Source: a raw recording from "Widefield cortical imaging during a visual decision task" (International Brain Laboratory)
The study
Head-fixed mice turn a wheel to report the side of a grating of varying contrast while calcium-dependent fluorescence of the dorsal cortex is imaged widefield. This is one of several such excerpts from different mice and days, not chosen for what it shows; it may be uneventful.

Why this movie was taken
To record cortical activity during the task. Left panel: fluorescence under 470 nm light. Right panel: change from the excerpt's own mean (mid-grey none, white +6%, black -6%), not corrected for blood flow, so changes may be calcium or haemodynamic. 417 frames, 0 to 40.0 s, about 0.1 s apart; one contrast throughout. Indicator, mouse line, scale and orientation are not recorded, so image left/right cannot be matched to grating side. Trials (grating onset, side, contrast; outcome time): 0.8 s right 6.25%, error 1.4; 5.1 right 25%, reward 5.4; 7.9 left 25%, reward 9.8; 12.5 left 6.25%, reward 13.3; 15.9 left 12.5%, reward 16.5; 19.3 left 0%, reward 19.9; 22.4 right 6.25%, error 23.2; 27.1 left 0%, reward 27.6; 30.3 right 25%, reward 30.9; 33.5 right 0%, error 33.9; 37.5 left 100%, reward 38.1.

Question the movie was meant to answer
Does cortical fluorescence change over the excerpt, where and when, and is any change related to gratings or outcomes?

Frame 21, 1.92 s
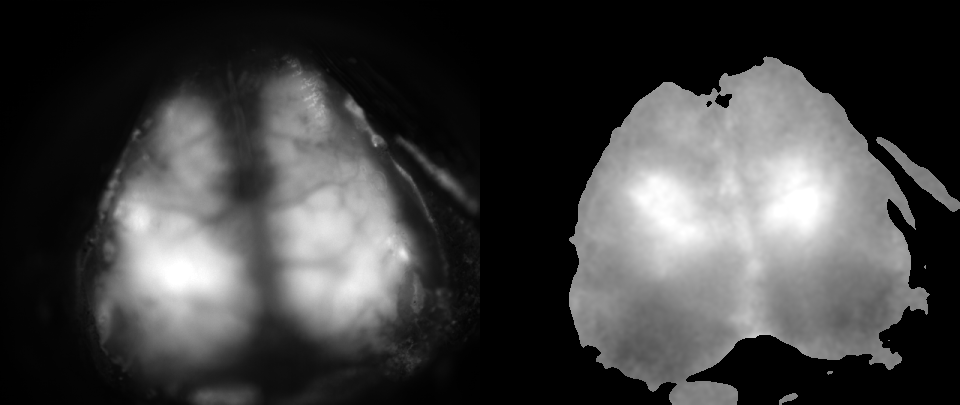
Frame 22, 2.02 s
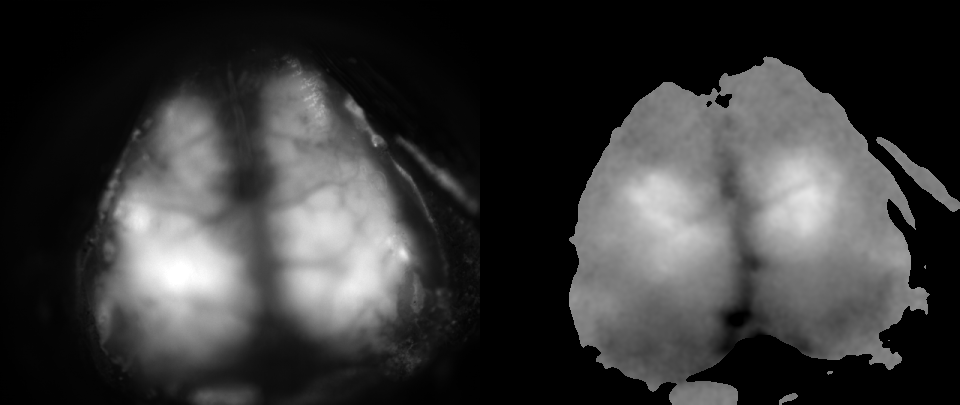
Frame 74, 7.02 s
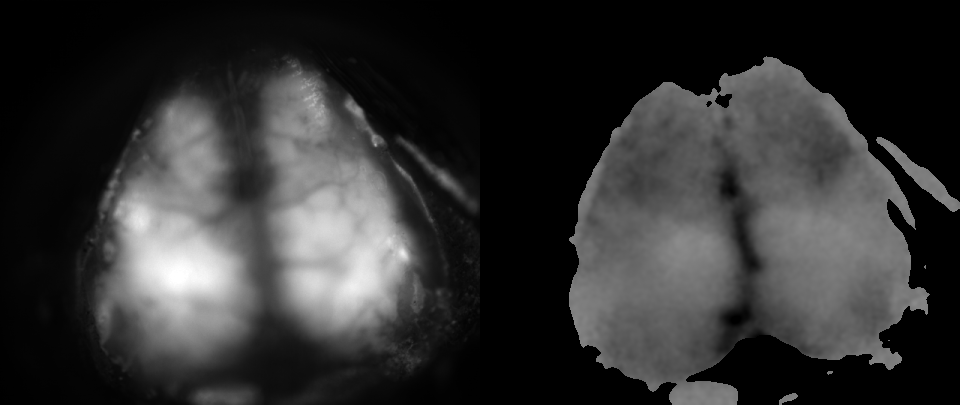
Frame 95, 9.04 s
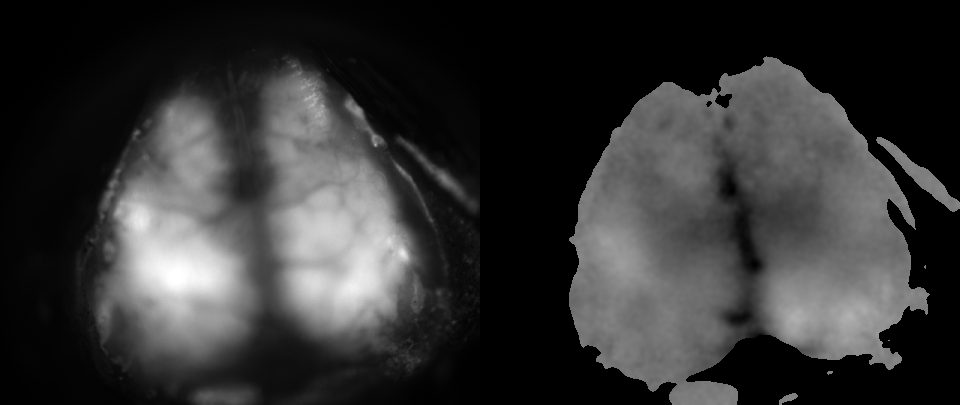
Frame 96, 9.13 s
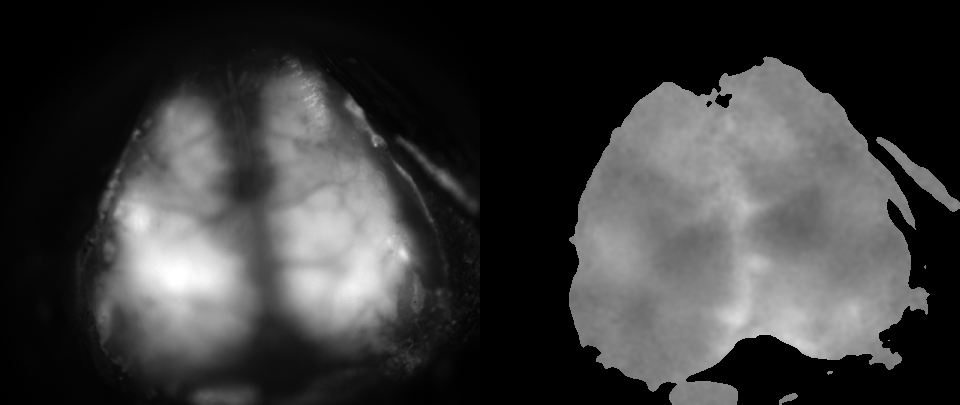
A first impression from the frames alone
The compact 'motor focus' contains a spot that reverses sign with the sagittal sinus, like a surface vein. Seen: a tiny elongated spot in what looks like one fixed place is brighter than its surroundings when the sinus flares (5.67, 10.00, 13.65, 23.27, 30.77, 34.04 s; faintly 1.06 s). It is darker than its surroundings when the sinus is dark (6.83-7.02, 11.35, 12.50, 35.38 s). Frontal dots behave similarly, bright at 23.27 s and dark at 11.35-12.50 s. Established: blood absorbs both excitation and emitted light, so a vein brightens as it loses blood. Inference: the sharp core is probably a vein segment sharing pressure or movement with the sinus. The notes' 'tiny focus' at 34.04 s, and part of the foci at 10.00 and 13.27-13.65 s, may therefore not be firing. A broader patch remains at 10.10-10.19 s with the sinus near its mean, so surrounding calcium activity is still likely. The apparent lead of this hemisphere needs rechecking.

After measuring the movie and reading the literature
A bright cortical dot behaves like a vein
A tiny spot inside a patch of mouse cortex that lights up around decisions brightens and dims largely in step with the brain's main surface vein, in all four recordings of this one mouse, so it is probably a blood vessel signal laid over a broader patch, though no blood measurement was available to prove it.

Widefield imaging looks through blood to see neurons. A vein that loses blood transmits more light and can pass for active cortex. The first reader suspected this of a sharp core inside a motor-cortex focus. The decisive test, a channel insensitive to calcium, cannot be run here, so what follows shows coupling to the sinus, not blood itself.

The core is real: about 15 by 7 pixels in one fixed place. Its contrast with adjacent cortex was positive at 20 of 20 sinus flares and dropped in 31 of 31 fast sinus falls, in the unclipped panel. Separate frontal dots follow the sinus too. In three of three further sessions of this mouse the spot is at the same registered position, positive at 55 of 56 flares. It is missing at the nominal place in two of two other mice, but they register poorly. Display clipping and subtraction of the excerpt mean cannot explain the coupling, which appears in raw fluorescence and in four files with different means.

Spot and patch are only partly separable. With a weak patch, contrast runs from -0.82% at low sinus to +0.51% at high; with a strong patch, from -0.32% to +1.22%. So the sinus dominates, but the patch adds half a percent or more. In the 6 June session the contrast is about zero when the sinus is high and the patch weak. The spot's total brightness, unlike its contrast, mostly follows nearby cortex (r 0.99). A minor calcium contribution therefore remains likely.

Other evidence speaks against a simple surface vein. The spot is not clearly dark in the mean image, and dark lines as a group barely follow the sinus. Bright rim specks lose contrast during flares, so some movement or defocus accompanies them; fitted shift and blur predict under a tenth of the effect, but depth motion is not excluded.

For reading this movie: the core at 34.04 s is mostly sinus-linked (0.67 of 0.86% in the fit), those at 13.27 and 13.65 s are mixtures, and the 10.00 s focus has a clipped core. The surrounding patches do not depend on the spot. With it excluded, the right side rose first at 9 of 11 outcomes, although the overall lag is about zero.

The nearest opened paper reports fast haemoglobin loss in draining and meningeal veins at locomotion; vessel-driven fluorescence with inert GFP is also known. Only the local case is new. The record does not mention it.

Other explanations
1. A real calcium hot spot (about 10% as the main cause; likely as a minor part). For: contrast rises with the patch at fixed sinus level, stays at 10.10-10.19 s, and in the 6 June session nearly needs the patch. Against: fall with the sinus in 31 of 31 fast falls, partial r 0.76 given the patch, similar distant dots. A fixed place on four days does not by itself exclude a fixed hot spot.

2. Brain motion or defocus (about 10%). For: rim specks r -0.64, fitted blur r 0.78 with sinus; shift also correlates (-0.31, -0.44). Against: shifts under 0.3 px; predicted effect at the spot -0.03 to +0.01% per sinus SD against 0.46% observed; partial r 0.81 after removing motion, blur and flank. Depth motion of a vessel against the skull is not excluded.

3. Display, clipping, excerpting or noise (under 2%). Subtracting the excerpt mean sets what counts as bright or dark, so the sign is relative; it cannot create the sinus coupling. The effect is in the unclipped fluorescence panel and in 4 of 4 files, each with its own mean.

4. Skull-marrow or bridging vessel (a variant of the leading explanation; untested). For: isolated dots, most not dark in the mean image.

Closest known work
Nearest: PMC11931294 (opened in passages). Locomotion causes a fast early fall of total haemoglobin in veins draining to the sagittal sinus and in meningeal veins. Same: fast venous blood loss tied to behaviour. Differs: reflectance spectroscopy, locomotion, no dot inside a calcium focus. What is left as new is only the local case: a sinus-locked dot inside a motor-cortex focus of a wheel-task mouse.

PMC12119086 (opened in passages): activity-independent GFP changes with blood vessels as much as activity sensors do, sometimes in vessel shapes. Same optical mechanism; differs in having no focal dot at a decision.

PMC4181491 (opened, a check, an abstract): most dural vessels (29 of 40) constrict in locomotion; all pial vessels dilate. Fits a dural vessel losing blood and speaks against a pial one; two-photon diameters.

PMC12408363 (opened in passages): same consortium and task; nothing equivalent in the passages read.

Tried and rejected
A wide ring (9-16 px) as the only reference: it mixes patch and spot, so a close flank was added. Rigid shift and blur: predicted amplitude too small at the spot. Delayed vein response: lagged sinus terms raise R2 only from 0.799 to 0.806. Vessel darkness as proof: fails, since the spot is not dark. The hemisphere's lead as a product of the spot: with the spot excluded and a sinus term removed, the half-rise came first on the right in 9 of 11 outcomes, by 0.10-0.38 s; but the whole-excerpt cross-correlation peaks at zero lag (0.926, against 0.923 one frame earlier), so the lead is suggestive only.

